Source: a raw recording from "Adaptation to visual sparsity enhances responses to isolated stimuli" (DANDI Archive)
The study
The authors use two-photon imaging of genetically targeted optic-lobe neurons in living, head-fixed Drosophila viewing light and dark patterns. They ask how motion-vision circuits adapt to stimulus sparsity, that is, whether contrast changes are rare and isolated or dense.

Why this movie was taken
It is one of many recordings, made across several cell types of the ON (brightening) and OFF (darkening) pathways to compare their responses. Here Tm1 neurons, OFF-pathway medulla cells, express GCaMP6f (brighter = more calcium) in a 2-7-day-old female (R41G07AD, R74G01DBD split driver). One optical plane; neighbouring columns of the lobe serve neighbouring points of the visual field. Top: fluorescence. Bottom: change from each pixel's clip median (grey none, white brighter, black dimmer). The clip is the first minute (0-59.69 s) of 15 min; 4 raw frames are averaged per frame, about 0.31 s apart at the stated 13 frames/s (the file also carries a conflicting rate of 3). Images are smoothed, background-subtracted and perhaps rotated or mirrored. Bleaching is uncorrected; alignment jumps were undone in 3 raw frames, and remaining whole-image jumps are not neural. Stimulus identity and times, and scale, are not recorded. The clip was not chosen for its content and may be uneventful.

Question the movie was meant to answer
Does calcium in Tm1 neurons change during visual stimulation, and if so where, when and in which direction?

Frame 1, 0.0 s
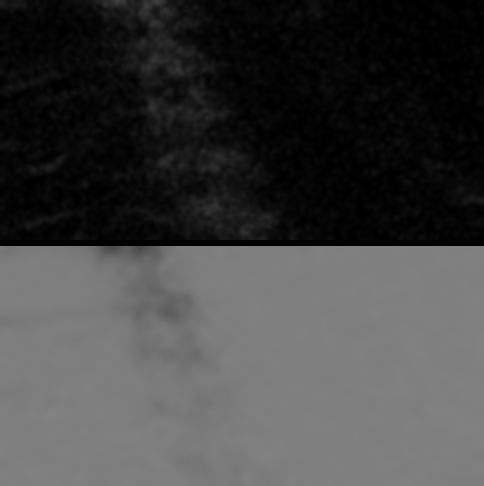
Tm1 neurons carry the darkening half of fly vision. Each column of the medulla holds one Tm1. From other work, it relays the lamina cell L2 to the lobula and releases acetylcholine onto the direction-selective T5 cells (PMC6338461). Its terminals gain calcium when a dark bar crosses their point in the visual field, but showed no response to bright bars (PMC8371135). GCaMP6f follows that calcium, more slowly than the voltage itself. The experiment asks how such signals change when contrast steps are rare or dense.

Here the Tm1 arbors form one continuous, patchy layer, with fine neurites, probably axons, running obliquely on one side of it. This could be the terminal layer in the lobula or a layer of medulla arbors; the frame alone does not settle which. Columns cannot be cleanly separated, so neighbouring arbors probably overlap.

The layer starts with less calcium signal than its typical level in this minute: GCaMP6f is below the median along much of the band, at about 0.4-0.5 of it toward one end and 0.6-0.8 toward the other. That would fit Tm1 cells at rest, with cells at the first end usually more active than this. A slight focus difference could also dim the layer, and one frame cannot separate these.

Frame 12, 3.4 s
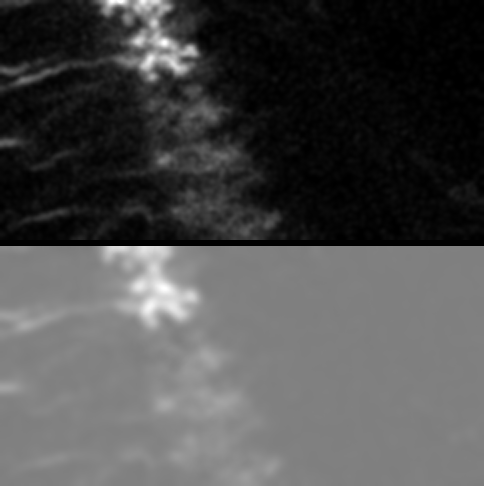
The Tm1 cells gain calcium, and they do so column by column rather than as one sheet. GCaMP6f rises along the layer by 0.6 s, including arbors at both ends. An arbor midway along then climbs to a peak near 1.8 s and fades over the next second, while neighbours at one end become the strongest responders by 2.8-3.4 s. Neurites leading into that end brighten with their arbors, so these are real calcium signals; a focus change would not favour different arbors in turn.

The likely cause is darkening at different points of the visual field at different times, relayed by L2, but the stimulus is unrecorded. The order is not a clean sweep, so it does not demonstrate a moving edge.

Active arbors now stand out as compact, branched tufts, so columns are more separable than I first wrote. Neurites entering from one side with little visible beyond favours axon terminals, probably in the lobula, without proving it.

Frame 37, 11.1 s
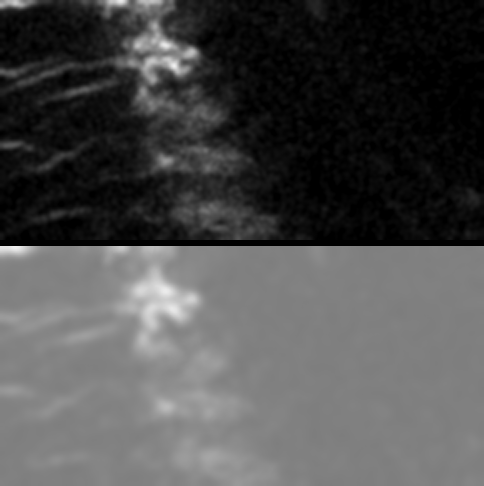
The Tm1 terminals gain and lose calcium together in a regular rhythm, about once every 2 s. After a dip at 4.3 s, GCaMP6f peaks near 5.2, 7.2 and 9.2 s and is climbing again by 11.1 s, with troughs near 6.3, 8.3 and 10.3 s. Arbors at both ends and between them take part, and so do the neurites, mostly within one 0.3 s step of each other. Small differences remain: at 9.8 s the end arbor is back at its median while an arbor midway along is still nearly twice its own.

Such regularity across many columns fits repeated darkening over a wide part of visual space better than unrelated local events. A second fly's Tm1 cells, in a recording of the same length from this study, pulse at the same times, so the stimulus probably sets the rhythm, although its content is unrecorded. The end arbor's first peak is its largest, but its neighbours' peaks barely shrink, so this is not clear evidence of adaptation.

I ruled out focus too firmly earlier, and slight depth shifts may alter single peaks. The layer moves only slightly during these pulses, however, which favours calcium.

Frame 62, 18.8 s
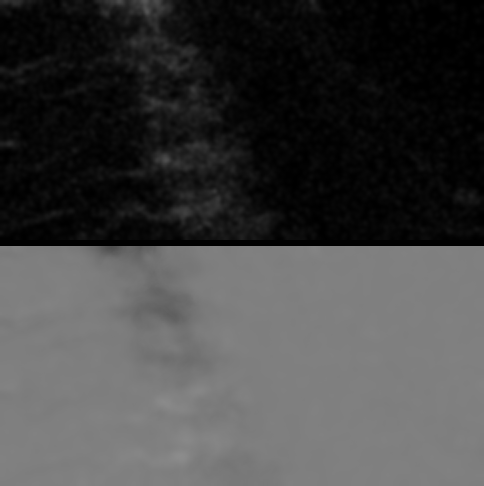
The Tm1 cells keep pulsing together, at about 11.4, 13.3, 15.4 and 17.5 s, and then stop. That makes seven pulses since 5 s, 2.05 s apart on average, each rising and falling within about a second along most of the layer. The same series ends at the same time in a second fly's Tm1 cells, so repeated darkening probably drove it and then ceased.

On top of the shared rhythm, neighbouring Tm1 cells can move in opposite directions, the clearest sign so far that each arbor carries its own signal. At 11.7 s the arbor midway along is still rising while the end arbor falls, and at 12.3 s it is at more than twice its median, with the single neurite entering it, while the end arbor is below its own. A focus shift alone would not easily produce that. This middle arbor, elongated across the layer from a bright entry point, is probably one cell's arbor. It lags the end arbor by about 0.2 s on average, so its point in visual space may darken slightly later or longer.

Calcium is below median nearly everywhere by 18.8 s. The end arbor's peaks are smaller than at 5 s, the others' hardly so. A faint oblique process beyond the layer at 13.5 s weakens my argument for terminals.

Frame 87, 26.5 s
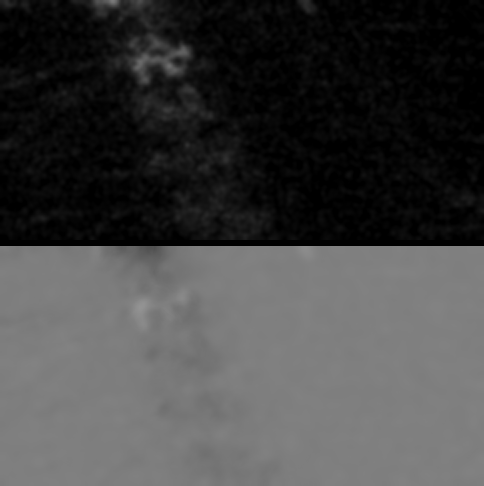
The Tm1 cells fall silent for about two seconds, and then most of the imaged layer responds once. The middle arbor is the last to lose its calcium, and from 19.4 to 21.5 s GCaMP6f sits at only 0.4-0.6 of the median everywhere, about where it began at 0.0 s. This is probably the resting level; the frequent pulses had raised the median.

At 21.8 s the two adjacent arbors toward one end and the middle arbor start to rise, with their neurites. The middle and far-end arbors peak at 22.2 s, the far end only modestly, then the pair and the tissue at that edge at 22.5-22.8 s, when the middle has nearly recovered. It is over by about 24 s. Darkening over several neighbouring points would fit, perhaps arriving first on the far-end side, though these steps are one frame apart. A second fly's Tm1 cells stay silent here, so this response may reflect a local stimulus outside that fly's imaged field, or something particular to this animal.

At 26.5 s one of the pair rises from rest to about its median while its neighbour stays low, so the two probably receive separate columnar input. A slight depth shift could contribute to so small a change. The active arbors show bead-like swellings, possibly synaptic boutons.

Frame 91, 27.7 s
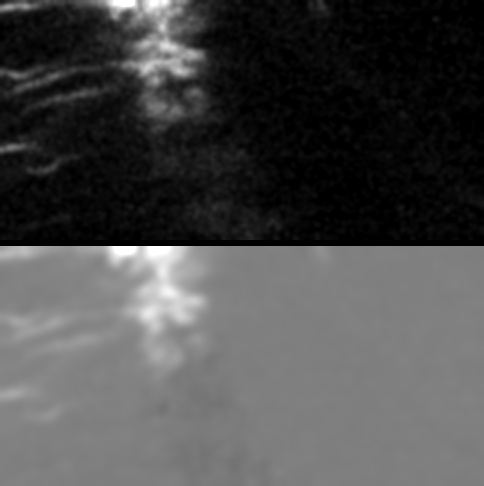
Several neighbouring Tm1 cells switch on strongly within about 0.6 s, starting at one edge of the imaged layer and then including the adjacent pair of arbors. The weak single-arbor response fades by 27.1 s, and at 27.4 s both of the pair sit at or below median while edge tissue and parts of two neurites are already bright. By 27.7 s GCaMP6f is high in the edge tissue and both arbors, but the far end stays at or slightly below median. This fits darkening over a limited patch of visual space; the order could reflect a moving dark edge, though two steps cannot show that.

One neurite brightens before the arbors, and two others are bright at 27.7 s beside a part of the layer that is still dim. That suggests axons lighting up before their terminals, perhaps because thin processes show calcium sooner, but their arbors may lie out of plane. A process beyond the layer peaks earlier, at 27.1 s, so separate timing extends there too.

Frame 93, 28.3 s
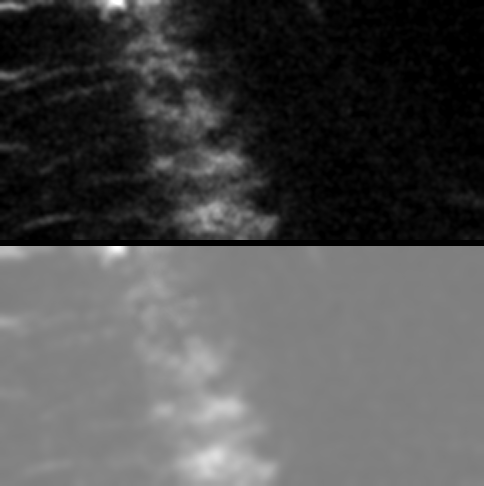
The Tm1 cells pass activity along the layer in order, the first clear sweep in this movie. At 28.0 s the arbor pair is strongly active, its second member much brighter than before, and the middle arbor has switched on while the far end is only beginning to rise. By 28.3 s GCaMP6f is highest in the middle and far-end arbors and has faded in the pair toward its median. Neighbouring columns view neighbouring points, so a dark edge or bar moving across visual space probably drives them in turn; the cells need not excite one another. The confined patch I described at 27.7 s was therefore probably the start of this sweep.

The neurite leading toward the far-end arbor is bright at 28.0 s, before that arbor, which strengthens the axon-then-terminal reading. One thing does not fit a single sweep: tissue at the starting edge dims sharply, then brightens again by 28.3 s. A second stimulus or a slight depth shift could explain that.

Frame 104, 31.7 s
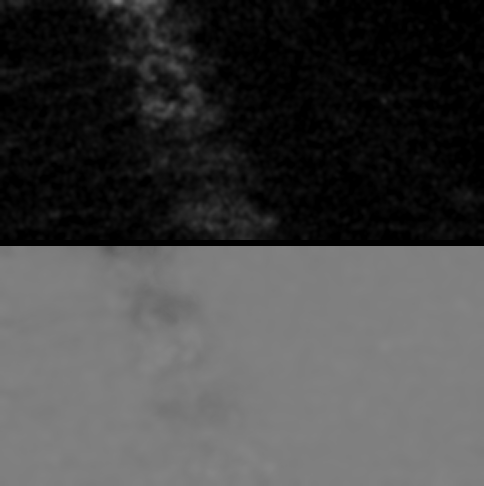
The Tm1 cells respond a second time, more weakly, before the layer goes quiet. By 28.9 s GCaMP6f climbs again in both arbors of the pair, in several neurites and slightly in the middle arbor; the edge tissue and the far end reach their second peaks at 29.2 s. Apart from the edge, which was already bright, the pair, middle and far end rise in about the same order as in the sweep, but the overlap is large and the steps are one frame apart. Darkening again at many of the same points would explain it. A second fly's Tm1 cells show the sweep at 28 s but no clear second rise, so this one may depend on where the imaged columns look, or on the animal. My single moving edge at 28.3 s was therefore too simple.

Calcium then falls across the layer, one neurite fading ahead of the pair, perhaps because thin processes clear calcium faster. By 30.5 s most arbors are near median; a weak patch at the pair's second member around 31.1-31.4 s does not last. At 31.7 s the pair's first arbor and the middle arbor are down to about 0.6 of their medians. The pair's ring-like branches look alike at 29.5 and 31.7 s but are much dimmer, favouring calcium loss over a focus shift.

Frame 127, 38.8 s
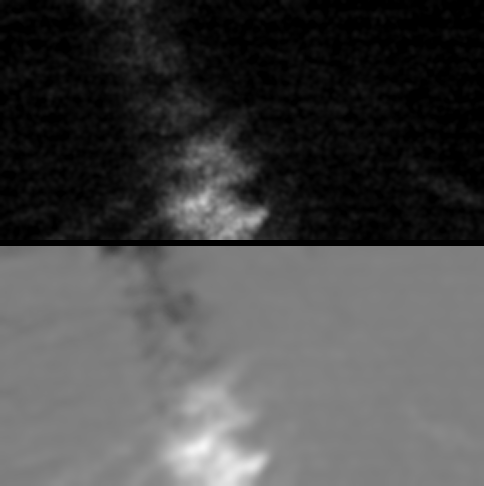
The Tm1 cells stay quiet for about six seconds, then the far-end arbor responds strongly and the middle arbor follows, without the pair. From about 33 to 38 s GCaMP6f sits at roughly half its median along the whole layer, apart from small flickers in the pair's first arbor. The same level held at 20-21 s, so it is probably resting calcium without local darkening, and there is no steady decline that bleaching would cause. A second fly's Tm1 cells are silent over the same seconds.

The far-end arbor has begun to rise by 38.5 s, and by 38.8 s it is about five times its median; the middle arbor, still at rest at 38.5 s, is then about twice its median. Darkening confined to the far end's part of visual space, or an edge entering from that side, would fit.

The pair and edge tissue look darker at 38.8 s, but the whole layer has jumped sideways in that frame and the pair's branches have blurred. With the shift allowed for, the first arbor is no lower than its resting level, so this is not evidence of inhibition.

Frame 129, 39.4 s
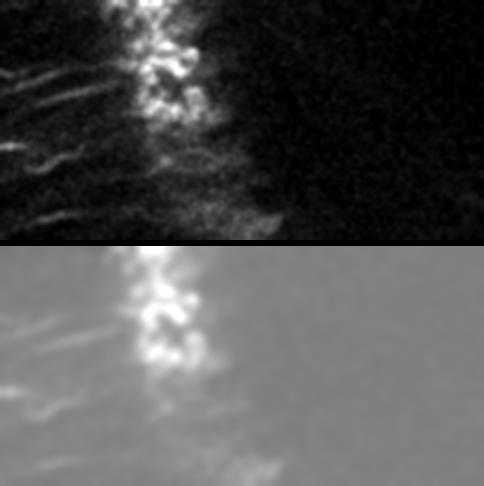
The Tm1 cells pass activity along the layer in the opposite direction to the sweep at 28 s. The far-end arbor leads, peaking at 38.8 s. By 39.1 s it is falling, the middle arbor is at its peak and GCaMP6f is highest in the pair's second member. By 39.4 s both arbors of the pair and the edge tissue are intensely bright, while the middle and far end have dropped to about twice their medians. The crossing takes about 0.6 s. A dark edge or bar travelling the opposite way across visual space would explain this, and a second fly's Tm1 cells sweep from the same end at the same moment. Inputs to T5, Tm1 included, are not themselves direction-selective in other work (PMC6917495), so sweeps both ways are expected. The far-end response at 38.8 s was therefore probably this sweep's beginning.

Neurites beside the pair brighten with their arbors, but the one toward the far end is clearest after that arbor's peak, which weakens the axon-first reading. The pair's branches sharpen abruptly from blur, so a depth shift probably exaggerates these changes and could distort the apparent order.

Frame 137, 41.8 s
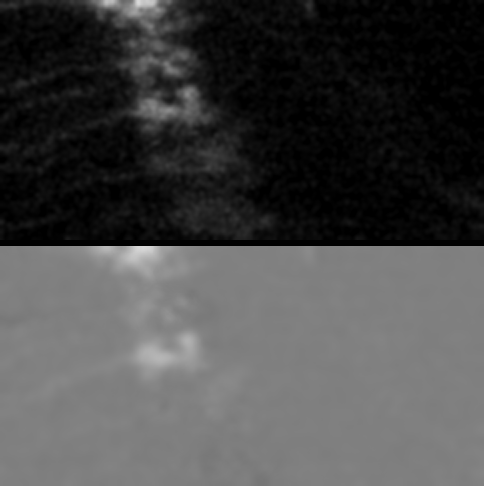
The Tm1 cells respond again before the first sweep has fully decayed, in the same far-end-to-edge order. Calcium in the pair drops sharply by 39.7 s while GCaMP6f rises modestly in the far-end arbor. The far end and then the middle arbor crest at about 40.0-40.3 s, the pair's second member at 40.6 s, its first at 40.9 s and the edge tissue at 41.2 s, as the far end returns to median. A second, slower dark edge or bar crossing the same points would fit. The response is weaker than the first in the far end, middle and pair, but the edge tissue is at least as bright as before, so adaptation cannot explain it uniformly; the stimulus may differ along the layer. A second fly's Tm1 cells show the first sweep but only a faint rise here.

By 41.8 s the edge and first arbor have faded, while the pair's second member, with the neurite entering it, is slightly brighter. A small process beyond the layer lights up at 40.0-40.3 s, as the first edge response falls. The layer has hardly moved at that moment, so this is probably a calcium response arriving after the edge rather than movement, although a depth change cannot be excluded.

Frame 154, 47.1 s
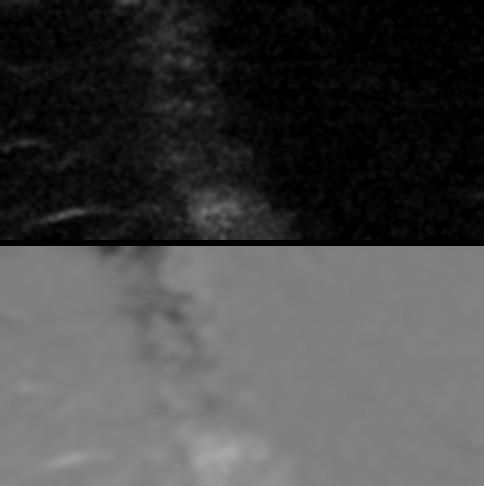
The Tm1 cells lose calcium over about four seconds, interrupted by a small local response, and then the far-end arbor responds while the pair stays quiet. By 42.8 s most of the pair's signal has gone. GCaMP6f then rises again in the pair's second member, peaking at 43.4 s, and in its first arbor and the edge tissue at 43.7-44.0 s, with a slight rise in some neurites, while the middle and far end do not change. The layer hardly moves during this, so weak darkening at these points is likelier than a focus change, though the branches do sharpen. By 46.2 s most arbors are near their resting level, consistent with darkening input ending and calcium being cleared.

At 47.1 s GCaMP6f rises in the far-end arbor to about twice its median and in the neurite leading toward it, probably because that patch of visual space darkened again. This could begin another sweep toward the pair, as at 38.8 s, but nothing has followed yet.

The pair's dip now is not good evidence of inhibition: the layer has moved sideways, leaving dark branch outlines with a paler fringe. The same movement may bring the sharply curved neurites into plane, although a sideways shift alone hardly explains the brighter arbor.

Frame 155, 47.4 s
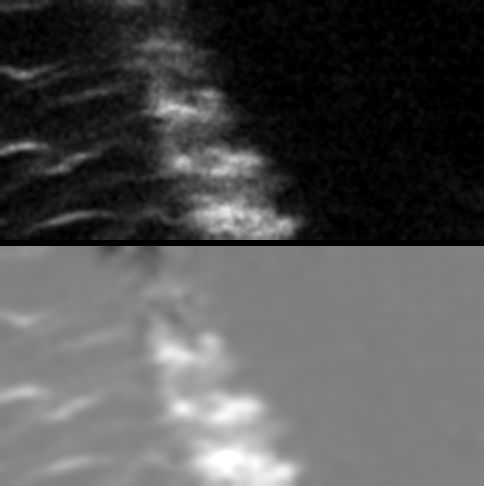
The Tm1 cells now respond across three neighbouring columns within about 0.3 s, so the far-end rise at 47.1 s was the start of a broader response. GCaMP6f climbs steeply in the far-end arbor, the middle arbor and the pair's second member. The pair's first arbor rises only slightly above its median, and the edge tissue stays below median. That gradient, with the far end leading, fits a dark edge entering from that side, as at 38.8 s. Here, though, the far end keeps rising as its neighbours switch on, so the dark region may be wider or faster-moving, or several points may have darkened almost together.

Several neurites on the entry side brighten too. The far-end neurite had already made about half of its rise by 47.1 s, when its arbor, joined to it by a thin curved segment, had made little more than a quarter; this restores some support for the axon-first reading. The layer is still displaced sideways and its branches sharpen, which may exaggerate the rise, but dim gaps between the bright tufts and the still-dark edge favour column-specific calcium entry.

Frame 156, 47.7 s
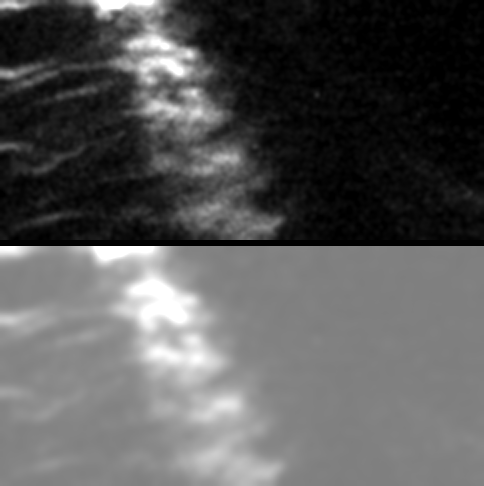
The Tm1 cells complete a sweep from the far end toward the edge, in the same direction as at 39 s. GCaMP6f surges in the pair's first arbor and in the edge tissue, which was below median 0.3 s ago. The pair's second member rises further, while the middle arbor weakens and the far end falls furthest, though both remain about four times their medians. A dark edge or bar crossing neighbouring points of visual space would explain this, and a second fly's Tm1 cells sweep the same way within about 0.3 s of this one, so near-simultaneous darkening, which I allowed at 47.4 s, now looks less likely. The lingering far-end calcium could simply be GCaMP6f decay.

The neurites follow the same gradient: those toward the far end fade, while the one running to the pair's first arbor is bright up to its entry point. It was already bright at 47.4 s, before that arbor, again fitting axon-first signals. The layer has also jumped back to its usual position, so a depth change may alter the amplitudes, but opposite changes along it favour calcium.

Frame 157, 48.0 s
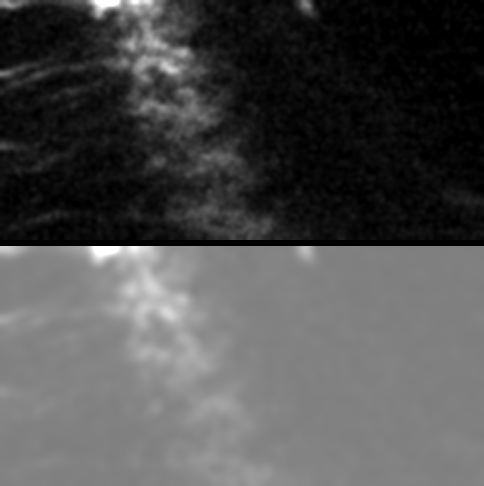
The Tm1 cells lose calcium along the whole layer once the sweep has passed, and the far end is closest to recovery. GCaMP6f falls in every arbor within 0.3 s: the far-end arbor is down to about a third of its peak and the middle arbor to about 40%, both still near twice their medians, while the pair keeps half or more of its peak, and part of the edge tissue, reached last, stays very bright. That gradient fits a dark edge having moved on, with each column's input ending in turn and its calcium being cleared. The neurites dim as well.

A compact process beyond the layer brightens just as the edge begins to fade. The layer shifts a little sideways, but the process is dim at most other moments with the same displacement, so it more probably gained calcium, as if the sweep had continued past the edge. A similar delay was seen at 40 s.

The drop along the layer is steep and nearly simultaneous, so a depth shift may exaggerate it. The pair's ring-like branches remain recognisable but dimmer, so calcium loss is still likely. I would not measure a decay time from this step.

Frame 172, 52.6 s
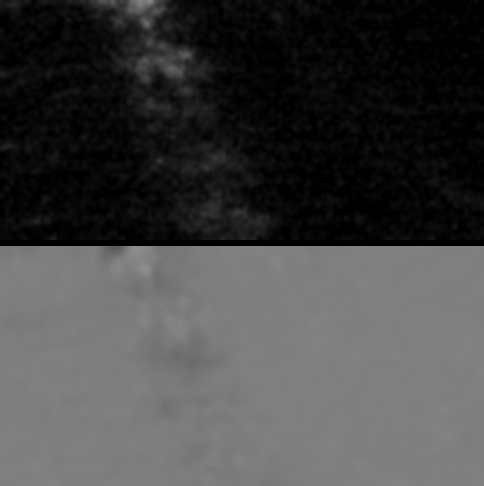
The Tm1 cells respond once more before the first sweep has decayed, in the same far-end-to-edge direction but more weakly and more slowly, and then return toward baseline. At 48.6 s GCaMP6f rises modestly in the far-end arbor while the pair is still low. The middle arbor and the pair's second member crest at 48.9 s, the first arbor at 49.8 s and the edge tissue at 51.1 s, which then fades by 52.6 s. The crossing takes about 2.5 s, against some 0.3-0.6 s for the sweep before it, so a slower dark edge or bar, or several separate darkenings, may be responsible. A second response also followed the sweep at 39 s in this order. A second fly's Tm1 cells show a small rise at 49-50.5 s too, which supports a weaker stimulus, but adaptation remains possible.

The neurite entering the pair's first arbor is bright at 48.6-48.9 s and fading as that arbor peaks, again fitting axon-first signals. However, the branches sharpen from blur between those moments, so a depth shift contributes.

By 52.6 s the first arbor and edge are near median, and the pair's second member is at about half of its own, probably at rest as calcium is cleared.

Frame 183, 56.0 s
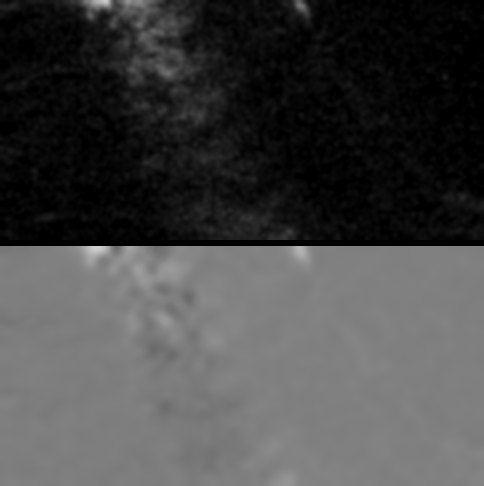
The Tm1 cells stay mostly quiet, with no sweep, while the pair's first arbor keeps a modest calcium signal of its own. Its GCaMP6f fluctuates around its median from 53.2 to 55.4 s, about twice its resting level, while the second member, middle and far-end arbors sit near rest, at 0.5-0.7 of theirs. Weak darkening confined to one point of visual space could explain this, but the arbor's branches alternately sharpen and blur, so a depth shift may account for part of it. The neurite leading to it is clearest at 54.2-54.5 s.

A compact structure at the starting edge becomes very bright from 54.2 to 54.8 s, is nearly gone at 55.4 s and partly returns at 56.0 s. The process beyond the layer brightens with it, at 54.5 and 56.0 s. At 54.5 s the layer is close to its usual position, and both were dim in most quiet frames with the same displacement, so a local calcium response at and beyond the edge is likelier than movement into view.

At 56.0 s paired bright and dark outlines across the pair show that the tissue has shifted sideways. Fluorescence spreading toward the edge, and a faint rise at the far-end border, could begin a new response, but I would not count either yet.

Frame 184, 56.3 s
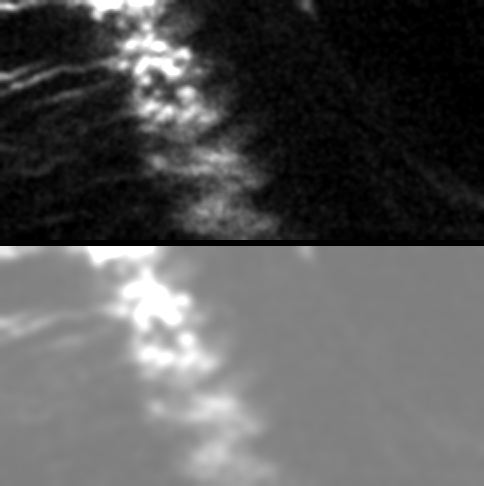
The Tm1 cells gain calcium along the whole imaged layer within about 0.3 s, ending the quiet spell. GCaMP6f is intense in the edge tissue and the pair, and clearly above median but weaker in the middle and far-end arbors. Darkening at many points of visual space, or a fast dark edge, probably drove them through L2. The direction is unclear: the gradient could be a sweep starting at the edge, as at 28 s, or one from the far end caught late, as at 47.7 s. The next frames should decide by which arbors rise or fade.

Neurites leading to the pair and edge brighten together with their arbors, while those toward the far end stay faint. They were dim at 56.0 s, so this response adds no support for axon-first signals.

The pair's branches sharpen abruptly and the process beyond the layer dims, so a return to focus probably exaggerates the rise. Its size across all arbors still favours calcium entry.

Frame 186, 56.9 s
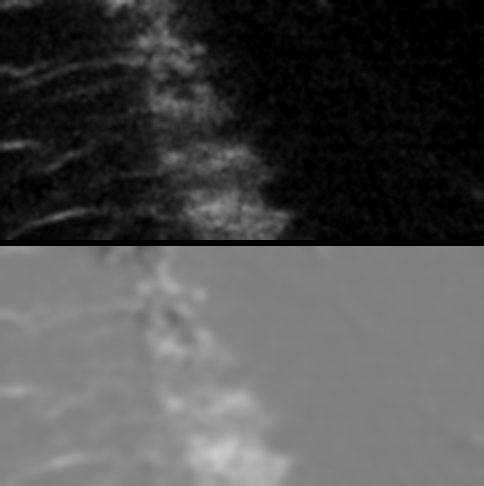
The Tm1 cells finish a sweep from the edge toward the far end, the direction seen at 28 s, which settles the choice left open at 56.3 s. By 56.6 s GCaMP6f has fallen steeply in the edge tissue and the pair's first arbor and less in its second, while the far-end arbor doubles and the middle arbor rises by about a quarter; both of these now reach their peaks, at about five to six times their medians. By 56.9 s calcium is lower throughout, with most remaining in the far end, less in the middle arbor and pair, and parts of the edge at or below median. A dark edge or bar crossing neighbouring points of visual space, with each column's calcium clearing after it passes, would explain this order. A second fly's Tm1 cells sweep the same way at the same time.

The far-end neurite lights up at 56.6 s, after its arbor had already begun to rise at 56.3 s, so axon-first timing is not general here. The layer has also shifted sideways and blurred, so a depth change probably steepens the final drop, but the opposite changes at 56.6 s favour calcium.

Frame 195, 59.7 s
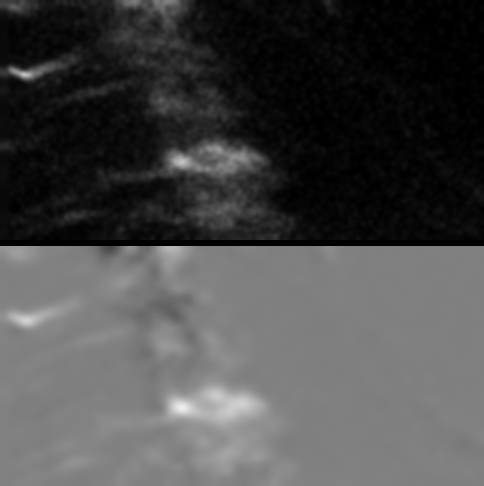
The Tm1 cells begin another edge-first response after a brief fall toward median, but it ends with one column dominating. By 57.8 s GCaMP6f is high in the edge tissue and the pair, and both arbors of the pair peak at 58.2 s. By 58.5 s the middle arbor is intensely active, with the neurite entering it, while the pair's second member has faded. The middle arbor holds that level through 59.1 s and is falling by 59.7 s; the far end rises only modestly, and parts of the first arbor are by then below median. A dark edge could explain the early order, but the sustained response probably reflects longer darkening at that column's point in visual space.

The middle arbor is about as strong here as at its peak in the sweep at 56.6 s, while the edge, pair and especially the far end are weaker than before. Second responses are therefore not uniformly weaker, and the difference varies by column. A second fly's Tm1 cells also respond again at about 58 s, so a second stimulus is likely.

A bent neurite appears with the response and the layer slides sideways by the end, so a depth shift may sharpen the middle arbor, but dim neighbours on both sides favour one cell's calcium rise.

